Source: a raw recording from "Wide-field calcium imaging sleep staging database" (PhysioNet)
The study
A collection of GCaMP recordings from 12 mice at 16.81 Hz, which the authors scored in 10 s epochs as wake, NREM sleep, REM sleep or artefact.

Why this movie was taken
It is one recording of many, from mouse Ms4; this minute was picked to hold a change of state if there was one, not for what it shows. The authors' scores are REM sleep for 0-30 s and awake for 30-60 s. It is live widefield imaging of the whole dorsal cortex, in one panel, front apparently up; no regions are labelled and single cells are not resolved. Grey level is the processed GCaMP calcium signal: mid-grey baseline, white +1.7%, black -1.7%, with one contrast throughout, set for this movie alone. Outside the brain is black. The whole-brain mean appears to have been removed, so shared slow waves are hidden and regions can look opposed; a bright area is high relative to the rest. The 504 frames cover 60 s, about 0.12 s apart, each the mean of 2 and enlarged 4-fold. Spatial scale, exact genotype and any stimulus are not given.

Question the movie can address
Does the pattern of relative calcium signal across the cortex differ between the scored states, and if so where and when?

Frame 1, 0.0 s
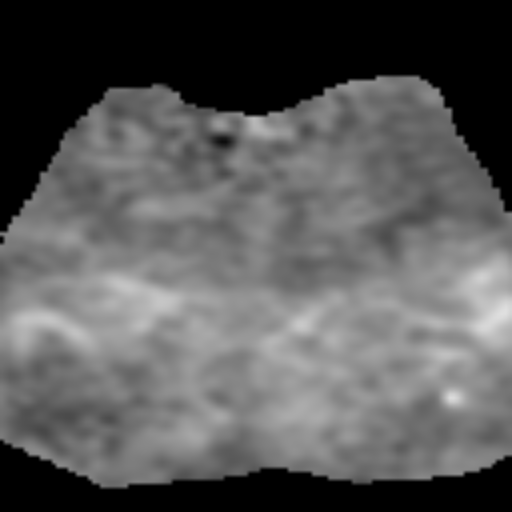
The dorsal cortex of a living mouse is seen through the skull or a window, with frontal and motor areas presumably toward the front, somatosensory areas at the sides, and retrosplenial and visual areas behind. In active neurons calcium enters through voltage-gated channels and GCaMP brightens, so each pixel pools the cell bodies, dendrites and axons of many neurons and follows spiking with a lag. Thalamic input and long-range cortical connections, including callosal ones, link these areas, while brainstem and basal forebrain neuromodulators set their shared state. In REM sleep, other work finds high cholinergic and very low noradrenergic tone, muscle atonia, and strong retrosplenial activity in mice; on waking, noradrenaline returns and movement recruits sensorimotor cortex. The experiment asks whether that switch redistributes cortical activity.

The mouse is scored as in REM sleep. The cortex is only modestly differentiated: a band across its middle to posterior part, strongest at the lateral margin of one hemisphere, sits above the brain-wide mean, while much of the front sits slightly below it. This could be a posterior bias of REM, but one frame cannot separate it from a passing fluctuation. The thin curved streaks and small spots may reflect vessels rather than neurons.

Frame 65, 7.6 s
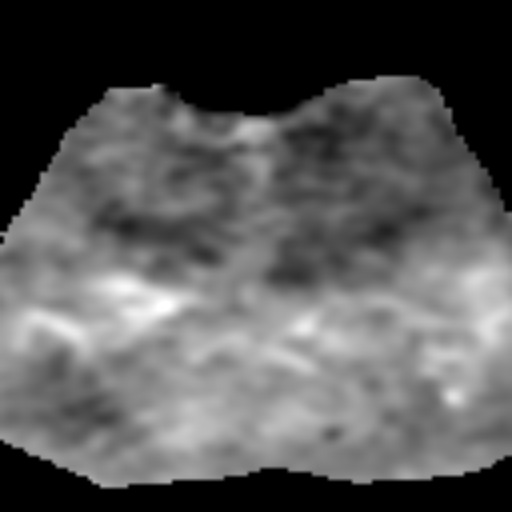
The REM-scored cortex is separating more strongly into a relatively quiet front and a relatively active back. Frontal and presumed motor areas sink further below the brain-wide mean in both hemispheres by about 2.5 s and are lower still at 7.6 s, while the middle-to-posterior band stays high throughout. That persistence makes a passing fluctuation less likely, though waking is needed for comparison. Within the band the balance shifts: the lateral patch that led at the start weakens after about 2.5 s, and a patch nearer the midline in the opposite hemisphere becomes the strongest.

The matching fall on both sides suggests shared thalamic, neuromodulatory or callosal influence, probably a slow change in regional drive rather than single bursts. Because the mean is removed, rising posterior activity alone could make the front look lower. The streaks stay in place as they strengthen, so blood-volume changes, which are large in REM in other work, may contribute.

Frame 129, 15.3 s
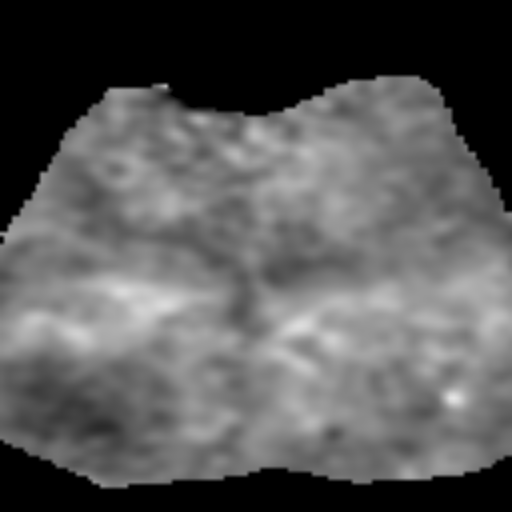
Frontal and presumed motor cortex climbs back toward the brain-wide mean while the mouse is still scored as in REM, so the front-to-back contrast is not fixed within the state. The deep frontal deficit lasts, with fluctuations, until about 13 s. It then lifts on both sides over about 2 s, more fully in one hemisphere, and by 15.3 s patches on both sides of the midline sit at or slightly above the mean. Low signal persists mainly along the rear border of the frontal zone. The contrast roughly halves, mostly because the front rises: lateral and parietal parts of the posterior band hold their level, while medial posterior cortex weakens, far more in one hemisphere.

The near-bilateral rise probably reflects a shared change in thalamic or neuromodulatory drive, perhaps phasic REM activity. An arousal with body movement is less likely, because the brain margins stay unusually steady at 13-15 s, but eye movements and EMG are not shown. One posterolateral region, perhaps visual cortex, sinks without a matching drop opposite, so local inputs also differ. The front midline surges briefly near 13.5 s before the strip turns from relatively high to low, possibly because the venous sinus follows mean subtraction or blood volume rather than neurons.

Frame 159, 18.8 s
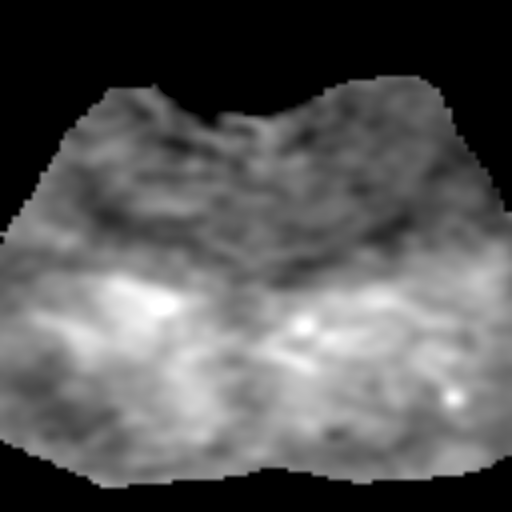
The REM-scored cortex returns to the quiet-front, active-back pattern, so the frontal recovery was a brief interruption and this contrast comes and goes within REM. The order is informative. A patch in the posterior band of one hemisphere strengthens from about 16.5 s while most of frontal cortex stays near the brain-wide mean. Low signal then spreads along the rear and lateral frontal border at 17.7 s, and by 18.3-18.8 s frontal and presumed motor cortex falls on both sides as relative activity spreads backward beside the midline.

The early patch points to local or regional excitation, whereas the fast bilateral switch within about a second probably reflects shared thalamic or cortical input. The medial posterior spread may include retrosplenial cortex, where other work finds strong REM activity in mice. Because the two changes coincide, mean removal could turn a posterior rise into an apparent frontal fall. The posterolateral region that sank earlier partly recovers but stays lower than its counterpart.

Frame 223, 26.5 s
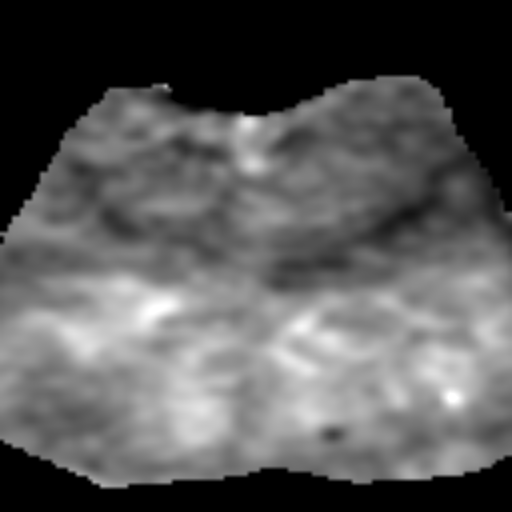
The REM-scored cortex holds its quiet-front, active-back arrangement for nearly 8 s, with no frontal recovery like that at 15.3 s, and strengthens it near the end. The front-to-posterior difference stays near 0.7-0.9% until about 25.3 s, then grows to about 1.1-1.3% by 26.5 s as both ends move apart. The rear frontal border stays lowest on both sides, so this looks like a sustained and then increasing difference in regional drive, although mean removal still hides which end leads.

Within the active back, the balance moves. Cortex flanking the posterior midline, probably retrosplenial and medial visual areas, weakens by 22.7 s mainly in one hemisphere, then is high on both sides from 24.0 s, while the earlier leading patch in one hemisphere shrinks. A one-sided dip suggests a local change, whereas the later paired rise fits shared thalamic or callosal input. The sunken posterolateral region moves nearer the mean, so its asymmetry was temporary.

The anterior midline rises by 20.2 s, extends backward at 21.4 s, then remains high only at its front end. Medial frontal neurons could contribute, but so narrow a midline strip more probably reflects sinus blood volume or slight brain movement. Nothing yet clearly marks waking.

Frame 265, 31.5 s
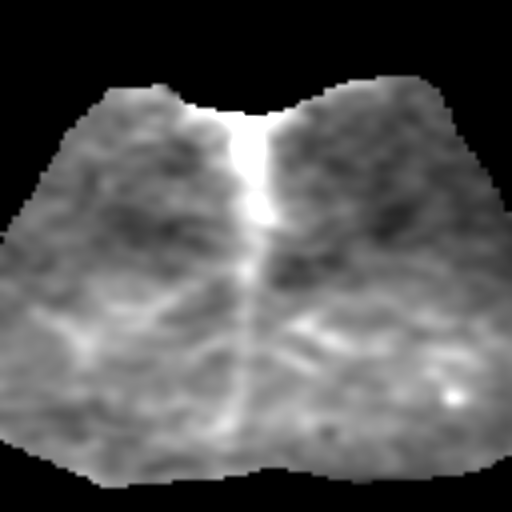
The REM-scored cortex drives its quiet front and active back to the strongest contrast so far, just as the brain leaves REM sleep. The front-to-posterior difference grows to about 1.5% at 30.0-30.7 s, with frontal and presumed motor cortex sinking furthest in one hemisphere, so REM-related regional drive probably intensifies toward the end rather than fading first. It then softens to about 0.9% by 31.5 s as the posterior band weakens and the frontal deficit becomes shallower, although a similar softening occurred within REM.

The front midline, low at 28.8 s, rises from about 29.5 s, strengthens and extends backward by 30.7 s, and at 31.5 s runs nearly to the rear, joined by oblique branches. That layout fits the superior sagittal sinus and veins draining into it, which contain no neurons. In other work, mouse arterioles constrict within a few seconds of waking from REM (PMC7758068), and less blood would absorb less light. From about 30.6 s, however, the rear margin swings between very high and very low within 0.1-0.2 s, far more than earlier in REM and too fast for vessels. The mouse has therefore probably begun to move, and brain movement could also lift the midline. The change falls close to the scored boundary, whose 10 s epochs cannot time waking exactly.

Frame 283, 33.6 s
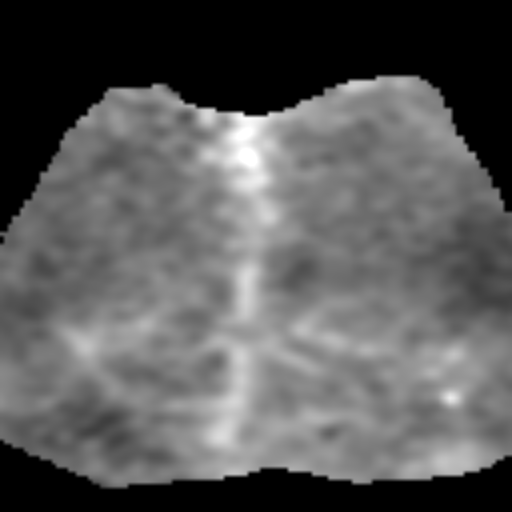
The cortex loses much of its quiet-front, active-back arrangement in two steps as the mouse probably keeps moving. The back goes first: the parietal patches that led in REM fall to near or below the brain-wide mean by about 32.1 s, further in one hemisphere, and then lead only weakly. Lateral cortex, perhaps somatosensory, falls with them, in one hemisphere from about 0.6% above the mean at 30 s to about 0.6% below it. Frontal and presumed motor cortex then rises to near the mean on both sides between about 32 and 33.6 s. Withdrawal of REM-related posterior drive followed by recruitment of motor areas would give this order, but mean removal could link the two, and a similar frontal recovery occurred within REM. One posterolateral region also sinks.

The rear brain margin flips from high at 31.8 s to very low in places at 32.2 s, while the midline weakens, surges and fades again. Venous constriction is too slow for such swings, so brain movement explains them better, although slower blood-volume change may help keep the midline high. A REM twitch could also move the brain, and no EMG is shown.

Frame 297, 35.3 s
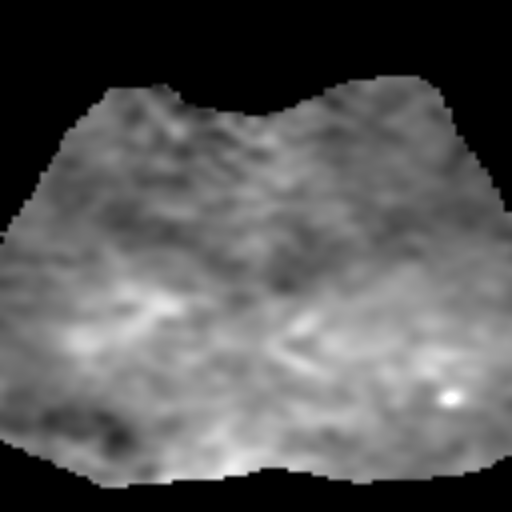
The mouse is scored as awake, yet its cortex swings back to a quiet front and an active back, which weakens my reading of the frontal rise at 33.6 s as motor recruitment on waking. After a midline and rear-margin surge at 34.2 s, the cortex stays nearly balanced until about 34.9 s. The middle-to-posterior band then recovers on both sides within about half a second and is strongest at 35.3 s, as frontal and presumed motor cortex falls. The difference reaches about 0.8%, roughly half its size just before the transition.

A shared thalamic or callosal input could drive this fast paired rise, perhaps with whisker or other sensory feedback reaching somatosensory and parietal cortex as the animal moves. Alternatively, REM-like regional drive may return after the scored boundary. The low posterolateral region does not join in, so its local drive or blood volume differs.

The midline signal largely disappears between 34.7 and 35.3 s, and fine frontal striping appears. Brain movement probably explains much of both, so the sharp frontal drop is not purely neuronal evidence.

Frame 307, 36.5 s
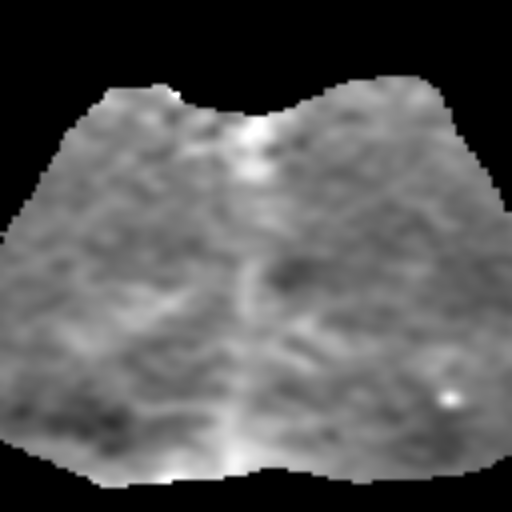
The awake-scored cortex lets its posterior activation subside within about a second, leaving front and back nearly balanced. The middle-to-posterior band is still strong at 35.5 s, weakens in steps on both sides from 35.7 s, and survives at 36.5 s mainly as a lateral patch in one hemisphere, while most frontal cortex moves toward the brain-wide mean. A brief volley of shared input followed by falling calcium would fit this time course better than my suggestion of REM-like drive outlasting the boundary, although REM also showed short interruptions.

Posterolateral cortex, perhaps visual, now sits low on both sides because the second hemisphere begins to sink around 35.5-35.7 s. Lower drive could explain this, as could slower blood-volume change. A compact medial patch at the rear frontal border stays low on one side only, suggesting a local neuronal or vascular difference.

The midline returns unevenly, strongest at its front, so sinus or movement effects probably continue.

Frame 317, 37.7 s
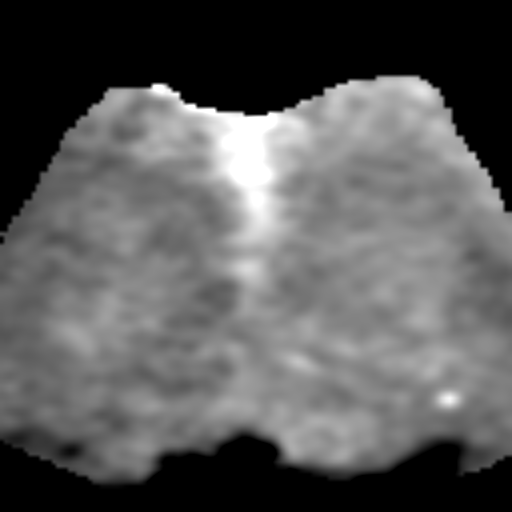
The awake-scored mouse is probably moving again, while its cortex stays close to balanced rather than returning to the strong quiet-front, active-back pattern. The rear margin swings from high at 36.7 s to low at 36.9 s, very low at 37.3 s, partly back at 37.5 s and lowest at 37.7 s, just as the front midline surges. Opposite changes at the two ends within 0.2 s are too fast for venous constriction and fit brain movement, though no EMG confirms it.

The slower neuronal candidate is in lateral cortex, perhaps somatosensory. The surviving patch in one hemisphere broadens from 36.9 s, a weaker counterpart appears opposite by about 37.3 s, and both soften by 37.7 s. Limb or whisker feedback could drive this.

The one-sided medial low patch fades by 37.7 s as a low spot becomes clearer across the midline, so displacement of vessels now rivals my local-activity explanation.

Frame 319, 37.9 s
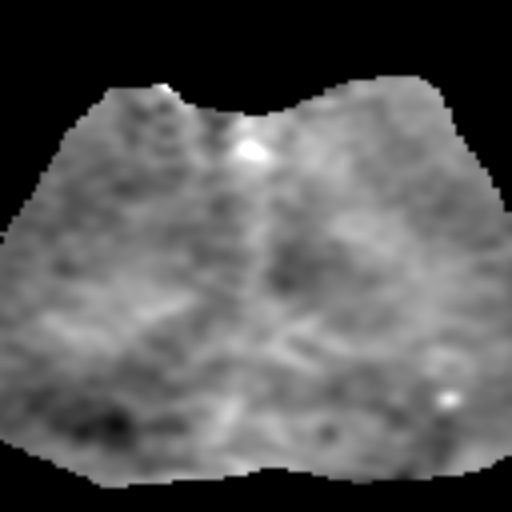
The awake-scored brain probably shifts and returns toward its resting position, and cortex on both sides brightens for a single moment in step with that shift. The front midline surge collapses by 37.8 s, but the rear margin darkens further and returns to about the mean only at 37.9 s. This fits a movement passing through the brain unevenly and corrects my calling 37.7 s the rear margin's lowest point.

Lateral and parietal cortex, probably including somatosensory areas, rises in both hemispheres at 37.8 s, and frontal cortex of one hemisphere rises as much, by about 0.5%. Parts of this rise halve within 0.12 s. Even a fast GCaMP6f mouse line has a half-decay near 0.14 s (PMC4177405), and the peak coincides exactly with the darkest margin, so displaced tissue or vessels are a better explanation than a response to touch or limb feedback, though a small neuronal part is possible. Mean removal would also lift everything as the margin darkens, but evenly, and medial cortex stays low.

Posterolateral cortex, perhaps visual, stays low in one hemisphere after the margin recovers, so slower neuronal or blood-volume change probably contributes. The low medial spot across the midline deepens, leaving local activity and vessel displacement unresolved.

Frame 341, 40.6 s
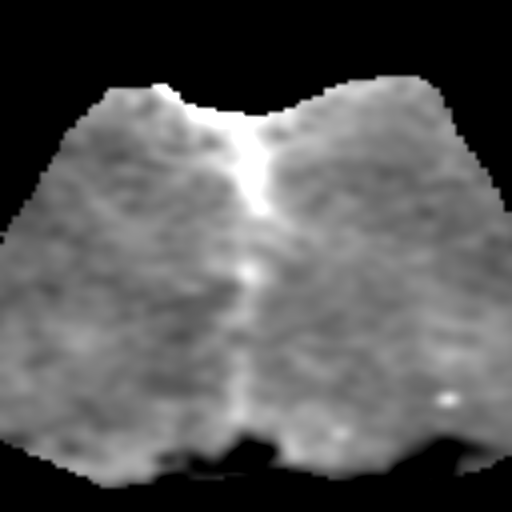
The awake-scored mouse is probably in a sustained bout of movement rather than making single twitches. The rear margin is very low at 38.4-38.8 s, high at 39.2 s, lowest at 39.7 s, mostly back at 40.1 s and low again at 40.6 s. Locomotion or grooming could do this, but no behaviour is recorded here.

Lateral cortex, probably somatosensory and parietal, is weak at 38.4-38.8 s, rises on both sides at 39.2 s, stays high at 39.7-40.1 s and largely subsides by 40.6 s. Because it stays high while the rear margin swings from high to very low, rhythmic limb or whisker feedback through the thalamus remains plausible, although displaced vessels probably sharpen its streaks.

The low posterolateral region and the low medial spot fade by 38.8 s, return at 39.2 s and are nearly gone at 40.6 s, when the midline surges along almost its whole length. Such quick reversals weaken my slow blood-volume reading and favour movement, with fast neuronal change still possible.

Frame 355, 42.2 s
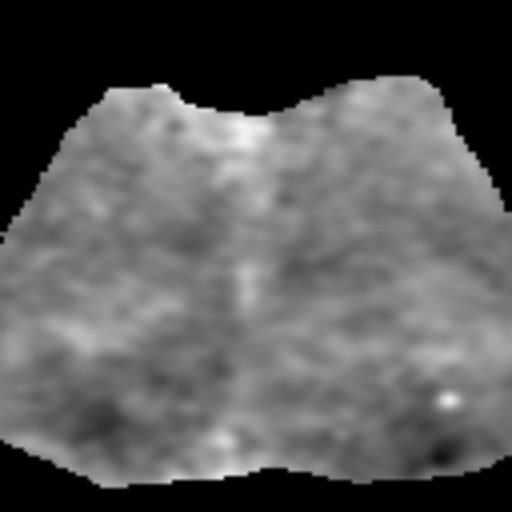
The awake-scored mouse is probably moving less and less, and its cortex settles into a mild contrast between lateral and posterolateral areas rather than the strong front-to-back split of REM. The rear margin is very low through 41.0 s, lifts for a moment at 41.2 s, drops again at 41.3-41.4 s, and only then recovers steadily, to near the mean by 42.2 s. The midline surge fades until 41.6 s, returns weakly at 42.0 s and fades again, as expected if the brain is settling back into place.

Lateral cortex, probably somatosensory and parietal, is already high in one hemisphere by about 41.0 s, while the margin is still dark. The other side joins by 41.5 s, and both stay modestly high with brief dips as movement signs shrink. Posterolateral cortex, perhaps visual, sinks further in one hemisphere and is low on both sides at 42.2 s. Limb or whisker input with weaker visual drive could produce this pairing, though slower blood-volume change could too. Its persistence after the margin recovers makes movement alone a less adequate explanation for the posterolateral low than I suggested at 40.6 s. Frontal cortex stays near the brain-wide mean.

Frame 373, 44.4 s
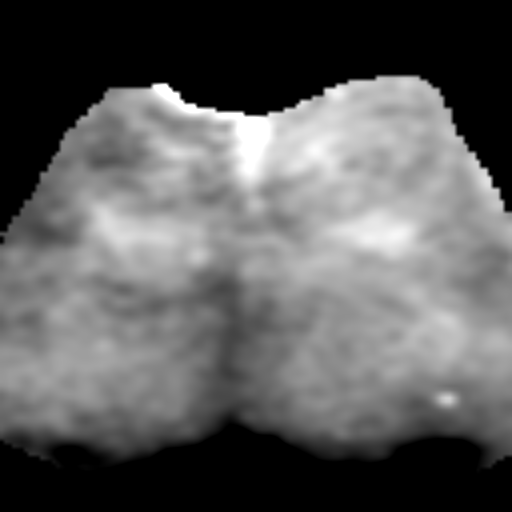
The awake-scored mouse probably makes a stronger movement after a brief pause, which makes the regional changes hard to assign to neurons. Contrast stays mild through 44.0 s apart from a short rear-margin drop at 43.3 s. The midline then rises along most of its length, the whole rear margin flashes very high at 44.1 s, and by 44.3-44.4 s it is extremely low while the front midline surges. Reversal within about 0.2 s fits the brain shifting or tilting better than blood-volume change.

Parietal cortex dips below the front on both sides at 44.1-44.3 s. At 44.4 s paired patches rise by about 1% near the rear frontal border, perhaps forelimb motor and somatosensory cortex, an area that sat low in REM. Motor commands and limb feedback could excite these neurons together, but the same areas have brightened weakly whenever the margin darkened since about 36 s, so a displacement pattern is at least as likely. Mean removal lifts everything when the rear collapses, but would not make two local patches, so their persistence matters.

Medial posterior cortex sinks on one side at 42.6 s, sharply bounded at the midline, then largely recovers by 43.3 s, leaving local inhibition or movement possible. The lateral activity noted at 42.2 s weakens by 42.9 s, so that arrangement was not a settled waking pattern.

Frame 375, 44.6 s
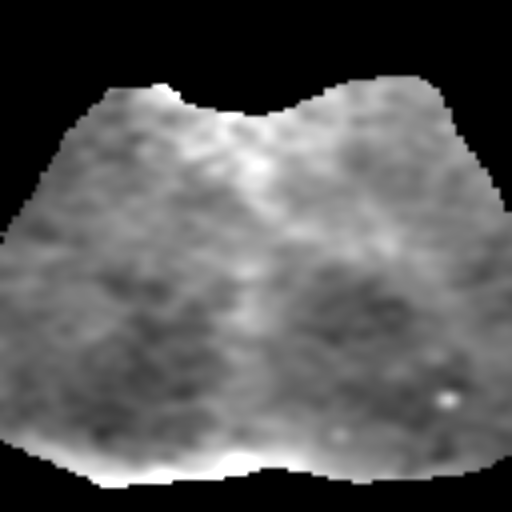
The awake-scored brain probably rebounds from the strong movement. The rear margin recovers from extremely low to near the mean by 44.5 s, then overshoots to very high at 44.6 s, while the rear midline switches from low to high. Reversal within 0.2 s fits the brain swinging back past its resting position, not vessels changing calibre.

The paired patches near the rear frontal border do not persist together: one halves by 44.5 s and has nearly gone by 44.6 s, while the other shrinks to a faint oblique streak at a bit under half its peak. Halving in about 0.12 s is at the limit of a fast GCaMP6f mouse line, whose half-decay is near 0.14 s (PMC4177405), so my sensorimotor recruitment reading weakens, though the slower second patch could retain some neuronal signal.

Medial frontal cortex stays high beside the midline as posterior cortex sinks again on both sides, reversing the REM contrast. Motor drive with reduced posterior input could do this. The posterior dip vanished while the margin was darkest and returned as it brightened, however, so movement probably shapes it, and this is not yet a waking pattern. The bright margin lowers other areas through mean removal, but evenly.

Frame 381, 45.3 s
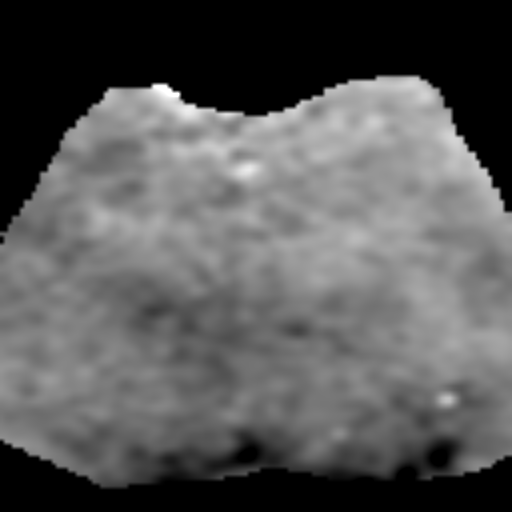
The awake-scored cortex keeps a mild version of the reversed contrast, with medial posterior areas below the front, so this pattern is less fleeting than I allowed at 44.6 s. The posterior low shrinks by 44.7 s as the rearmost cortex recovers, leaving a band on both sides of the midline, probably parietal and retrosplenial, that was relatively active in REM. It is deepest in one hemisphere at 44.9-45.0 s, then softens by 45.2-45.3 s.

The band stays low while the rear margin flips from very high to very low, so margin movement alone explains it poorly. Reduced thalamic or neuromodulatory drive, or local inhibition during movement, could lower calcium there, though mean removal could also make it follow a frontal rise.

Movement probably continues: the front midline surges at 44.9 s, fades at 45.0 s and partly returns at 45.1-45.2 s. The sharp edge along the midline may therefore be displaced sinus.

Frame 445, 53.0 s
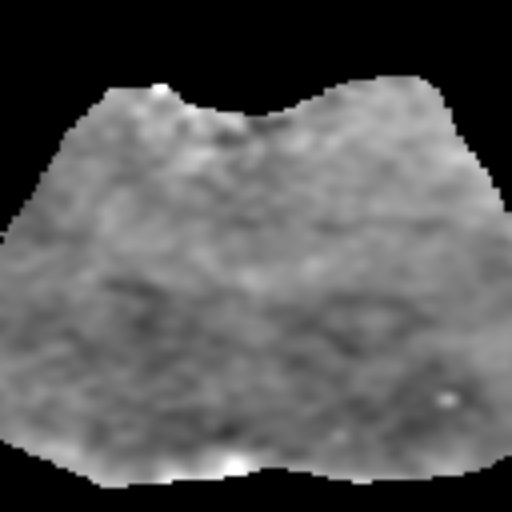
The awake-scored cortex builds and holds a reversed contrast, with posterior areas below the front, so this now looks like more than the brief movement effect I suspected at 44.6 s. Front and back are nearly balanced at 46.6 s. Low patches then emerge on both sides of the posterior midline by 49.1 s, probably in parietal or medial visual cortex, become clearest at 50.5-51.7 s and soften but persist at 53.0 s, while frontal cortex stays modestly high.

The rear margin goes from low to high between 49.1 and 50.5 s without abolishing this pattern, so movement alone explains it poorly. Waking could sustain frontal and motor drive while posterior input falls, though mean removal hides which end changes. The slow build and the curved outlines of the patches also fit rising blood volume absorbing more light.

Posterolateral cortex, perhaps visual, stays lower in one hemisphere through most of this period, so a local neuronal or vascular difference probably persists.

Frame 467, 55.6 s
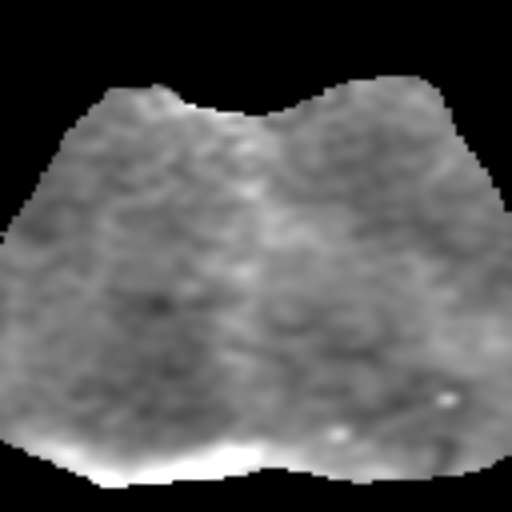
The awake-scored cortex keeps a mild version of its reversed contrast until about 55.1 s, then loses it as the mouse probably moves again. The rear margin turns from high to very low by 53.8 s while the front stays modestly high, so the pattern again outlasts a margin swing. The low patches beside the posterior midline are interrupted for a moment at 53.7 s and again at 54.3 s, returning by 54.6-54.8 s. The second interruption lifts one patch by about 0.7% within 0.12 s, while the margin rebounds at the same time. That is too abrupt for vascular filling and hard to explain by neurons regaining drive, so movement probably masks the patches rather than cortex recovering.

By 55.6 s frontal and presumed motor cortex falls to slightly below the mean in both hemispheres, the midline rises along most of its length and the rear margin becomes very high. Reduced motor drive could contribute, but the coincidence favours brain movement, and the bright margin lowers everything slightly through mean removal. One hemisphere's medial posterior cortex stays low with a sharp midline edge. The reversal is therefore recurrent but not a stable signature of waking.

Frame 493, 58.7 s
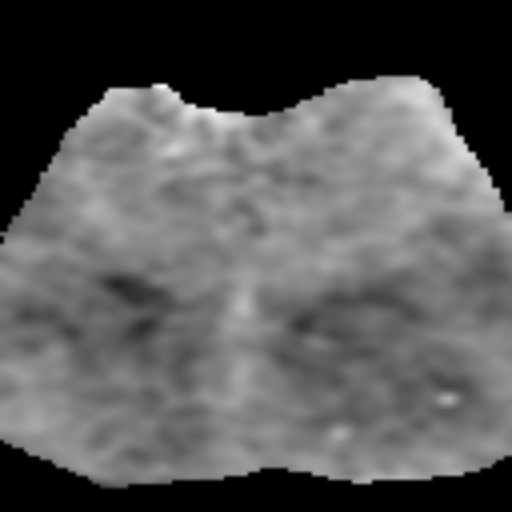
The awake-scored cortex recovers its frontal side, passes through near balance, and then rebuilds the reversed contrast, with parietal and medial posterior areas below the front, in the band that usually led during REM. Frontal cortex returns to about the mean at 55.7 s, in the same 0.12 s as the rear margin flips from very high to very low, which strongly supports brain movement as the main cause of its fall at 55.6 s. Front and back are almost equal around 56.9-57.1 s.

A lateral patch in one hemisphere, perhaps somatosensory, is high around 56.7-57.1 s, then weakens unevenly and has gone by 58.3 s. Low patches emerge in medial parietal cortex of the other hemisphere by 57.6 s, weaken at 58.2 s and deepen on both sides at 58.7 s, when the rear margin is close to the mean. Less shared thalamic drive could lower these neurons together, but the compact, curved outlines and brighter posterior midline also suggest vessels or displacement.

This minute therefore favours an active back in REM and a balanced or reversed pattern in waking, with overlap, movement and mean removal limiting that reading.

